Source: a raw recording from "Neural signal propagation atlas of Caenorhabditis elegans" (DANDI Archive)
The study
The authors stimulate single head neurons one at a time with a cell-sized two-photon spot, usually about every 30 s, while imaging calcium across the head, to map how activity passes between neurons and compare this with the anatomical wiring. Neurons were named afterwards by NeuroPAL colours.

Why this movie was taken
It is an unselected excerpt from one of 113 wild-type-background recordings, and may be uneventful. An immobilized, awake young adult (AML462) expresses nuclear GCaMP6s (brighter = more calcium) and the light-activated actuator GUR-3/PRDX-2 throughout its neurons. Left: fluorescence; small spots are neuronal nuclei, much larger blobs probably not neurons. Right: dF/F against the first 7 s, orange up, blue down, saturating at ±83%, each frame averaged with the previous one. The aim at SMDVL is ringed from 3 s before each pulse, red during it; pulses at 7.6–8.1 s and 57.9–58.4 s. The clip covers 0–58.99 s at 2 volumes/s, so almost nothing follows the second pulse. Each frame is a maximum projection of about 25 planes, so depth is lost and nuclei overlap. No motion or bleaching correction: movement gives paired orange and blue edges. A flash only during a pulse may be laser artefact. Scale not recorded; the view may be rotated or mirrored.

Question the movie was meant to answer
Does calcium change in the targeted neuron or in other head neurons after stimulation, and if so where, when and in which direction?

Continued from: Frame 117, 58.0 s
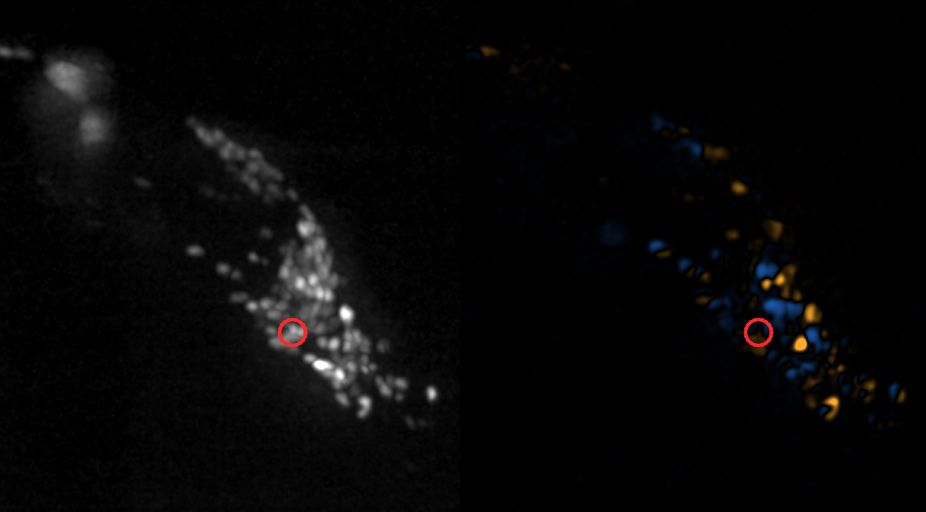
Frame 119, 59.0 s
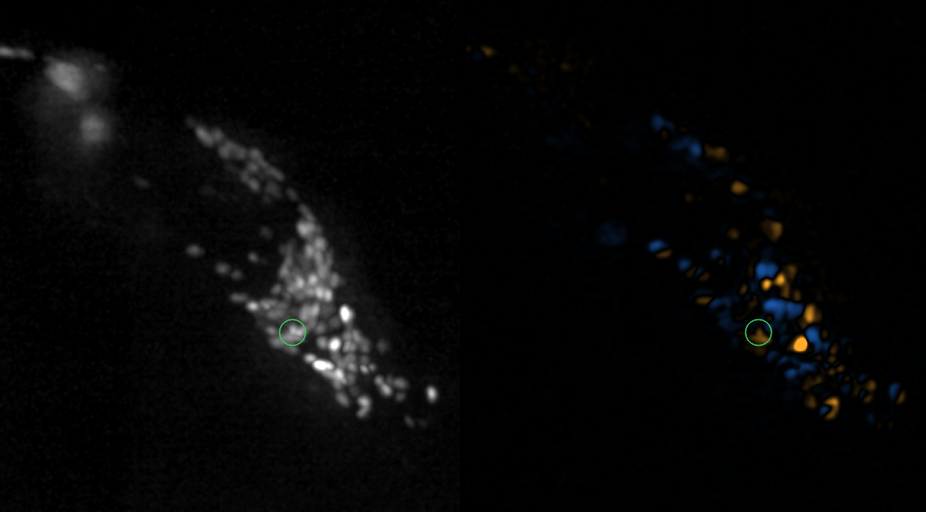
SMDVL is probably starting to respond to its second pulse. The lower half of the targeted nucleus brightens at 58.5 s and stays bright at 59 s, about a quarter above its level over the previous ten seconds and well outside its earlier flicker. At this moment the strongest new rise relative to ongoing flicker anywhere in the ganglia lies inside the targeted spot. Neighbouring displacement edges barely change, and a laser flash should be gone by 59 s; the first pulse produced no such brightening. Light acting on GUR-3/PRDX-2 could therefore be depolarizing SMDVL and admitting calcium. Caution remains because two brighter nuclei overlap the target and flicker, a faint rise along the same edge preceded the pulse, and only two volumes follow its onset clearly.

No other neuron shows a clear new response. The two active central neurons only flicker, with one dimming slightly at 59 s, while the nucleus beyond SMDVL stays raised and the low patches persist. The recording ends about 1 s after pulse onset, so it cannot show whether SMDVL's rise grows or reaches its partners.

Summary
The worm's head neurons signal mostly through graded potentials. Depolarization admits calcium, which nuclear GCaMP6s reports with a delay, and light on GUR-3/PRDX-2 should depolarize SMDVL. From 0 to 7.5 s most neurons stayed near baseline apart from a tissue twitch at 2 s. After the first pulse (7.6–8.1 s), SMDVL showed only faint rises at 13–19 s that flickered together with distant nuclei, and then sat at or slightly below baseline.

A different pattern built up independently. A central group of neurons brightened from 25.5 s and was dominated by two adjacent nuclei by 30 s; these roughly doubled, then declined by a quarter to a third after about 47 s. Nearby bright neurons fell to about half. Beyond SMDVL, one neuron rose strongly from 37 s and kept climbing to about three times its start, another went from low to raised between 30 and 42 s, and the bright cell between them lost more than half its signal after about 45 s. This is probably slow spontaneous activity, though lasting depth changes could contribute. A diffuse non-neuronal body showed two similar transients, starting at 2.5 and 33 s. The head deformed at 47.5 s, probably from a muscle twitch, and relaxed within about a second. After the second pulse (57.9–58.4 s), SMDVL brightened by about a quarter at 58.5–59 s.

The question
Partly. SMDVL gave no detectable response to the first pulse: it stayed near baseline through 12 s, and its later flicker followed movement. After the second pulse its nucleus probably rose. The increase was upward, began within about 0.6 s, persisted at 59 s after the light was off, and was the most significant new rise in the ganglia at that moment. Overlapping nuclei, a faint earlier rise along the same edge and the end of the clip keep this from being conclusive. Calcium changed in many other head neurons, up in some and down in others, but no such change can be attributed to stimulation: the central rise began 17–18 s after the first pulse and the strong rise beyond SMDVL almost 30 s after it. The clip ends too soon to test partners after the second pulse. Failure to detect a response does not exclude weak activation or weak connections.

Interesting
1. Neurons changed slowly and in opposite directions. The central pair and two neurons beyond SMDVL rose while two bright central neurons and the bright cell beyond SMDVL fell; most sampled neurons changed little, which argues against bleaching. This could be a switch of motor state: in restrained worms, AVA command neurons and RME motor neurons show long-lasting anti-correlated activity [PMC13661047]. Confidence is moderate that calcium changed and low for the cause, since rotation in depth could mimic part of it. Tracking with a calcium-insensitive nuclear marker, and NeuroPAL names, would test it.

2. Nuclei near the tip of the tapering file dimmed by 40–50% between about 28 and 42 s, while another nucleus in the file brightened by about half. They could be motor neurons following the same change of state. Confidence is low, since displacement could contribute. Marker-corrected traces compared with identified command neurons would test it.

3. The diffuse non-neuronal body tripled its signal twice, about 30 s apart, each time for several seconds and with a similar time course. The first began before any light, so stimulation did not start it. Confidence that this is a recurring calcium transient is moderate; identifying the cell and following it through the full recording would show whether it is rhythmic.

